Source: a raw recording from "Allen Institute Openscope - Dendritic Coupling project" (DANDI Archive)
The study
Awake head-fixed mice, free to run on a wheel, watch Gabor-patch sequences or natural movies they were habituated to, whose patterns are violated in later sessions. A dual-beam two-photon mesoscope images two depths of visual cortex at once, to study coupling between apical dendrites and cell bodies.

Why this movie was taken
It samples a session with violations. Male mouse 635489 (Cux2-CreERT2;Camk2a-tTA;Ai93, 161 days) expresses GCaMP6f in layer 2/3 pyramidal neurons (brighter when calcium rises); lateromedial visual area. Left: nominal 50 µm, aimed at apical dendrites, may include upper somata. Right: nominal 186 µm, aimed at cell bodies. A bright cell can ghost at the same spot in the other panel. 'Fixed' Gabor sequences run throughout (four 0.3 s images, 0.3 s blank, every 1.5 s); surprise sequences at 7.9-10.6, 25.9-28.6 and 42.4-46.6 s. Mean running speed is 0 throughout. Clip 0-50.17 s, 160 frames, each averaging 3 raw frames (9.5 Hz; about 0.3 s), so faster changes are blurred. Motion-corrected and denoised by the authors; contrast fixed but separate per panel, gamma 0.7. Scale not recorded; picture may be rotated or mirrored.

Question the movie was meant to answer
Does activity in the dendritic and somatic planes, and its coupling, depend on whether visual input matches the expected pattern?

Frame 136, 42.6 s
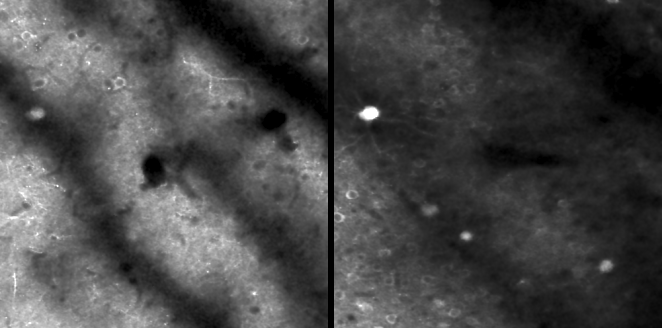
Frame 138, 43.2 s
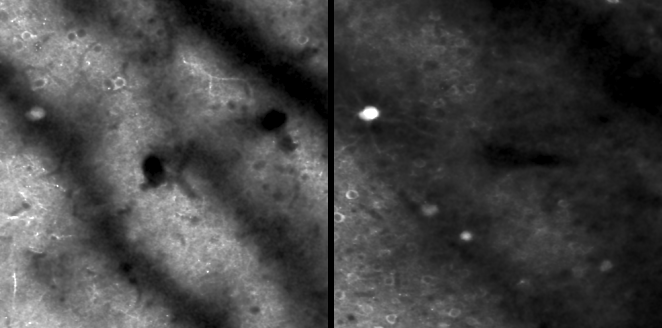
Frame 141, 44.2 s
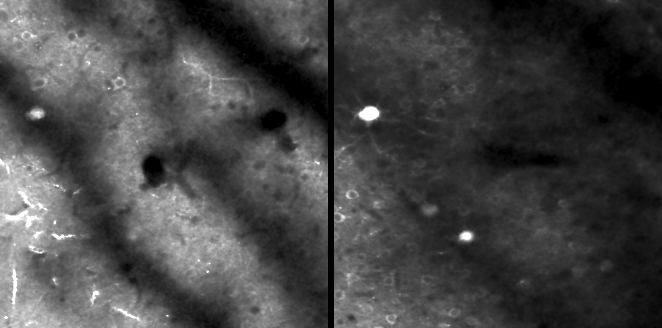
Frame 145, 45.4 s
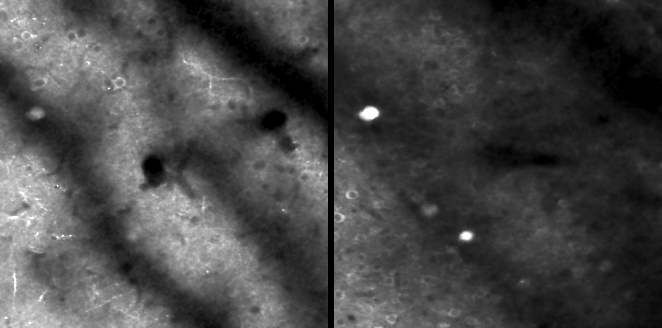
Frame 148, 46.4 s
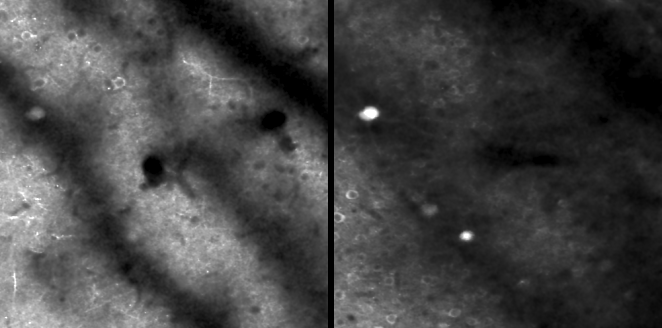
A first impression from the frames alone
The widest dendritic event recruits extra branches that lead the lower cell's known tuft by one frame. At 43.9-44.2 s the branches that followed the lower cell at 36.3-37.2 s light again, with further branches that were dark at 36.6 s and rise one frame earlier. The upper cell's dendrites relight in the same frame, yet this tuft stayed dark in that cell's other bursts. Possible readings are an unseen neuron firing just before, fuller recruitment of one tuft (for example a dendritic spike), or shared top-down input. It falls in a surprise, but the lower cell's earlier burst with its branches at 36.3 s lies at nearly the same sequence phase without surprise, so phase is a rival to surprise.

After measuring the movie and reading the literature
Two interleaved dendritic tufts, not one recruiting more
The extra dendrite branches that seemed to be recruited just before a known cell's own branches lit again the next day while that cell was quiet, and stayed dark in the one earlier burst that lit the cell's own branches, so they most likely belong to another neuron.

The shallow plane contains many thin apical dendrites beside a large vessel; the deep plane contains cell bodies. At about 44 s a broad set of branches lights. The first reader saw that some had followed the lower deep cell at 36-37 s, that others were new, and that the new ones rose first. The pixels bear this out. It is the shallow event with most separate patches in the clip. By frame 140 the new branches have made about 65% of their rise, the older ones about 24% and the lower soma about 32%. Clipping, averaging of three raw frames, denoising and pixel choice could change this gap; on unsaturated pixels the ratios are 0.38 and 0.22 with overlapping ranges. The lead is a fraction of a frame, seen once.

Does one neuron recruit more of its tuft, or do two overlap? Three tests would settle it (z-stack tracing, raw frames, full session) and none can be run here. What can be tested is whether the new branches fire without the lower cell. In the one earlier burst that lit the cell's own branches, 7 of 8 new patches stayed at baseline. A day later 6 of 8 lit together again while the lower soma was flat, and displaced copies of the mask gave no such signal. Across both days 6 of 7 rises of the lower soma came without them, though three were too small to light its own branches either. The simplest reading, inferred, is the tuft of another layer 2/3 neuron interleaved with the lower cell's.

Some results cut the other way. Next day the lower cell's own branches answered it only weakly, and two of their four patches brightened with the new tuft, by spill or by genuine sharing. Fifteen days earlier those branches did not match the lower cell, under poorer alignment. So the separation of the new branches from the lower cell is firm, and the older branches' ownership less so.

The upper deep cell rose in the frame of both new-tuft events, but 9 of its 10 detected rises in the main clip left the tuft dark. Branches that ignore back-propagating spikes without local input are known in layer 2/3 (PMC8979587); with two events and no visible link I give this 12%, slightly less for the gating form.

Surprise is not needed: the next-day event precedes that clip's first surprise. Predominantly tuft-wide firing is described in layer 5 (PMC6974354), and overlapping tufts are expected with this labelling (established knowledge). The result is ordinary: a warning against assigning neighbouring branches to one cell from a single shared event.

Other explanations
R1. Fuller recruitment of the lower cell's own tuft (dendritic spike): about 5%. For: overlapping territory, shared event, 2 of 4 A patches up in the next-day B event. Against: B lit with the lower soma flat; B absent when A was brightest. It would need a large tuft event without somatic signal.

R2. B is the upper cell's tuft, entered only in some bursts: about 12%. For: 2 of 2 B events start in the frame of an upper-cell rise (rise correlation 0.33, p 0.019; next day 0.69, p 0.012; post hoc, uncorrected). Against: in the main clip only 1 of 10 detected upper-cell rises has B (the list includes one weak dendrite-only rise and one split burst), though deep dendrites were as bright or brighter in others; no connecting path visible.

R3. B belongs to the deep cell at (96,209): about 2%. For: rises with B next day (0.51, p 0.006). Against: strong firing at main f125 and next-day f86, 103, 131 without B.

R4. Shared input to several neurons: compatible with the main reading; explains coincidence, not ownership. Untested.

R5. Surprise: not supported. The next-day event (about 4.4-5.7 s) precedes that clip's first surprise (7.8 s). Both B events fall at similar sequence phase (about 1.4 s, frame precision); 2 events cannot show locking.

R6. Artefact: under 1% for the event, which has branch shapes recurring across days. Averaging of 3 raw frames, the authors' denoising and clipping could distort the size of the lead, but could not make B dark at f116 or lit next day.

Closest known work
Nearest: PMC6974354 (passages opened): layer 5 tufts in awake V1; transients mostly tuft-wide and soma-coupled; about 3% branch-specific, limited to small events. Same: one neuron's branches light together, which supports reading a large separately firing set as another neuron. Differs: layer 5, V1, individual neurons.

PMC8979587 (passages opened): in layer 2/3 cells back-propagating spikes bring no calcium into certain branches without local synaptic input. Same: a mechanism for R1 and R2. Differs: somatic and dendritic recordings and glutamate uncaging in individual cells.

PMC10860604 (passages opened): related Gabor-violation design, population responses; no paired planes.

PMC10192216 (search listing only): dataset descriptor of the V1 precursor.

Left as new: nothing general; only the case of these two tufts in this field.

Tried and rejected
- Choosing B by brightness at frame 140 biases the lead upward; repeated with masks from frames 141 and 142 and unsaturated pixels. The lead shrank, same direction.
- Looked for a soma matching B: upper cell, (96,209), (20,150), (57,318), (47,253) each fail in an event or in decay. (57,318) rises at f139-140 and is gone by f141; outside the registered next-day field.
- A as a follower of the lower cell next day: rise correlation 0.38 (p 0.006), but A also correlates with the upper cell (0.42) and (96,209) (0.26) that day, and per-patch responses are weak. Not relied on.
- rec_15984122: A peaks at f78 and f109, lower cell at f118 and f122, which goes against A following the lower cell; alignment is weaker (r 0.64-0.77). Undecided.
- Other mice: up to 20 patches rise together in rec_15985589, so a many-patch event is not peculiar to this clip. Those tufts were not clustered.

